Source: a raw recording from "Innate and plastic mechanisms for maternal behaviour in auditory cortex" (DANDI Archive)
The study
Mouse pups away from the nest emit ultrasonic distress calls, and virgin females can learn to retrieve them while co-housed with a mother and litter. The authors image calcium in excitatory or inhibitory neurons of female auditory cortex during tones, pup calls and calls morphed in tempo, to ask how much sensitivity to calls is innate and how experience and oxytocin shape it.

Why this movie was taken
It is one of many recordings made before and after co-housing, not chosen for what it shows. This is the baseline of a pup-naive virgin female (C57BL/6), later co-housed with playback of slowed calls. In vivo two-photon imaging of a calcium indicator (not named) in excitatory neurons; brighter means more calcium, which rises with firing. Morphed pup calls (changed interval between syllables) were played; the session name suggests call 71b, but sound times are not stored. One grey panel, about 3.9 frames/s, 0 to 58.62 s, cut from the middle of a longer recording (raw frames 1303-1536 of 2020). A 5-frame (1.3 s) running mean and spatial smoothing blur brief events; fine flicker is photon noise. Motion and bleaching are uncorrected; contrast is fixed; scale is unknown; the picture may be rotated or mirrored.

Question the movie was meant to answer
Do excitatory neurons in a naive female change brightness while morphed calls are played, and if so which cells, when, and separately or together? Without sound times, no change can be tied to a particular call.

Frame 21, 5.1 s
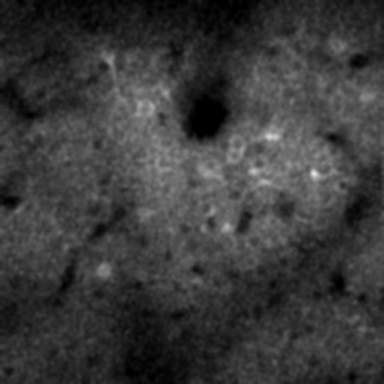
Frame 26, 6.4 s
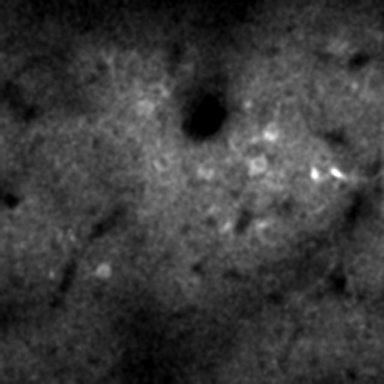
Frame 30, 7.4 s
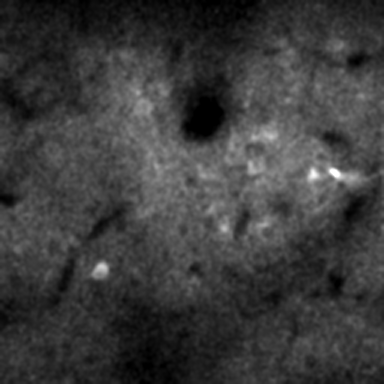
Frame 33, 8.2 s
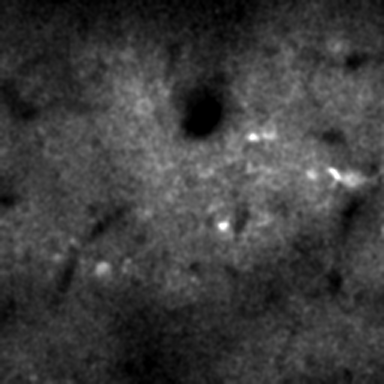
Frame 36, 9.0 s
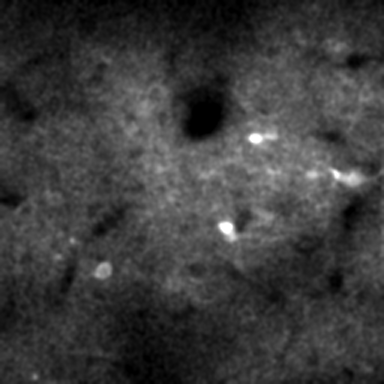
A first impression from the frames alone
One neuron brightens about every 10 s for the whole movie, while its touching neighbour does not. Seen: the rim of this cell peaks near 4.5, 14.6, 24.7, 35.6, 45.3 and 55.5 s, with intervals of about 9.7 to 10.9 s and no cycle clearly skipped. The dominant neuron against it bursts at irregular spacing. Inference: the simplest explanation is a response to a sound repeated about every 10 s. That would make it a candidate reliable sound- or call-responsive cell in a pup-naive female, and reliability on every cycle would be unusual given the sparse, variable responses reported in auditory cortex. Sound times are missing, so an internal rhythm or periodic tissue movement remains possible.

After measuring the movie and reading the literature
A sound-locked neuron beside an unlocked one
In a mouse with no pup experience, one auditory-cortex neuron brightened on all six 10.2-second cycles of a one-minute clip, probably each time a sound was played, while the very active neuron touching it followed no such schedule.

What cannot be tested comes first. There is no sound log, blank trial or silent control, and only six cycles of a longer recording. That sound drives this rhythm is inferred.

What is seen: two patches around a dark nucleus, a spot and a crescent, brighten together while the dominant soma beside them is often quiet. The crescent is the cleaner readout. It brightens on 6 of 6 cycles, the first only weakly, with a period of 39.99 frames or 10.24 s. Cycles correlate at 0.70, best at 40 frames, and shuffled traces rarely match (p 0.001-0.005). The spot's larger-patch trace fails this test, because light from the dominant soma reaches it. The dominant soma is not locked. A second neuron, top left, responds on 5 of 6 cycles about 1 s later.

The regularity probably belongs to the experiment. The recordings last 2020, 1220 or 820 frames, each 20 plus a multiple of 40 (checks and inference). In another naive female, NV57, two clear cells respond on 5 of 5 cycles with the same period, peaking at raw-frame phase 3 of 40, against 2 here. A phase match this close has about a 3 in 40 chance alone, so it supports the exact shared period rather than proving it. Against this, four of five other movies show no locking, including both others from this mouse. In recording 147 the matched position answered one predicted onset only. Sparse responses, a shifted plane or other stimuli could explain that, but none was tested.

Could processing have made it? The 5-frame running mean and smoothing broaden events and blur onsets, but they cannot create a 40-frame cycle in two cells and not their neighbour. The movie is one plane, not a projection. The excerpt limits the count to six cycles. Whole-field sharpness shows a weak 40-frame cycle (0.20), which falls to 0.03 once active cells are masked; shift, neuropil and plane similarity show none. Depth itself was not measured. The crescent rises up to 2.8 frames before raw multiples of 40, earlier than NV57, and extra blurring does not reproduce that. It is left unexplained.

The claim is therefore two cells in one movie and two in a second animal, from two of six movies. Tempo tuning, call preference and general reliability are untested; all six cycles may be one stimulus.

The biology is ordinary. The source abstract reports excitatory sensitivity to prototypical calls in naive females, though the paper could not be opened. The nearest opened paper, PMC5830453, already shows a pup-vocalisation-responsive neuron beside an unresponsive one. What remains is a practical lead: trials of 40 raw frames may let the archive's unaligned movies be read by trial. The stimulus log and all 2020 frames would decide it.

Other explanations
1. Internal rhythm (about 3%). For: 4 of 5 other movies show no locking. Against: period exact in frames, second cell locked, same period and close phase in NV57.
2. Movement or focus (about 2%). For: whole-field sharpness has a weak 40-frame cycle (0.20), and the movie is not motion-corrected. Against: that falls to 0.03 without active cells, so most of it is the cells' own brightening; plane similarity, shift and neuropil show none. True depth was not measured.
3. Light from the dominant neuron (about 1%). It contaminates the spot (r=0.69), not the crescent (-0.04).
4. Chance pick (about 1-2%). 10 of 3364 patches at 40 frames against 1 at each control period; onset-phase scan 3-5 patches at raw phases 0-3, median 0 but maximum 3 elsewhere, so the phase scan is weak in this movie. In NV57 it is strong (11-17 against a maximum of 4).
5. Other trial-locked events, such as shutter noise or arousal (about 5%). Not separable without blank trials.
6. Spot and crescent are two processes rather than one soma (about 25%; affects identity only). No membrane can be traced.

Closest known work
Nearest opened: PMC5830453 (by passages), two-photon targeted patch recording in upper auditory cortex showing a neuron that responds to pup vocalisations beside one that does not. Same: side-by-side contrast. Differs: wriggling calls, anaesthesia, spikes. Left as new: only this instance, in calcium, without sound times.
PMC7459331 (opened by passages): sparse cells with reliable trial-by-trial responses to trained sounds, weaker and less reliable when naive. Differs: training, noise, chords.
PMC11538960 (opened by passages): two-photon responses to ultrasonic syllables, 10 presentations; differs: P12-21 mice, male calls, anaesthesia.
PMC2214813 (opened by passages): sounds strongly drive under 5% of neurons in awake rats.
PMC12685297 (opened by passages): describes high trial-to-trial variability in auditory cortex.
PMC7677212 (source): not openable; abstract seen in the record.
PMC7269667, PMC5991210: search abstracts only, local tuning heterogeneity.

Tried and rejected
Anticipation: crescent half-rises lie 0-2.8 frames before raw multiples of 40, against 0.4-2.2 after in NV57 cells A and B. Blurring NV57 further did not move its half-rises earlier, so averaging is not shown to explain the gap; noisy ramps and unknown onset remain, and nothing is claimed.
A third NV57 site: correlation only 0.28, p=0.045, 4 of 5 cycles; dropped from the count of clear cells.
Delayed response of the dominant neuron: steepest rises at raw mod 40 = 5, 17, 27, 10, 16, 9, 35, 1; too scattered and few.
An isolated patch at (296, 38) exceeds 0.4; not followed up.
Pixel counts at 48-50 frames rest on 4 cycles and were ignored.
Earlier count of 14 patches with raw-ring background was replaced by the 10 located patches of a check.

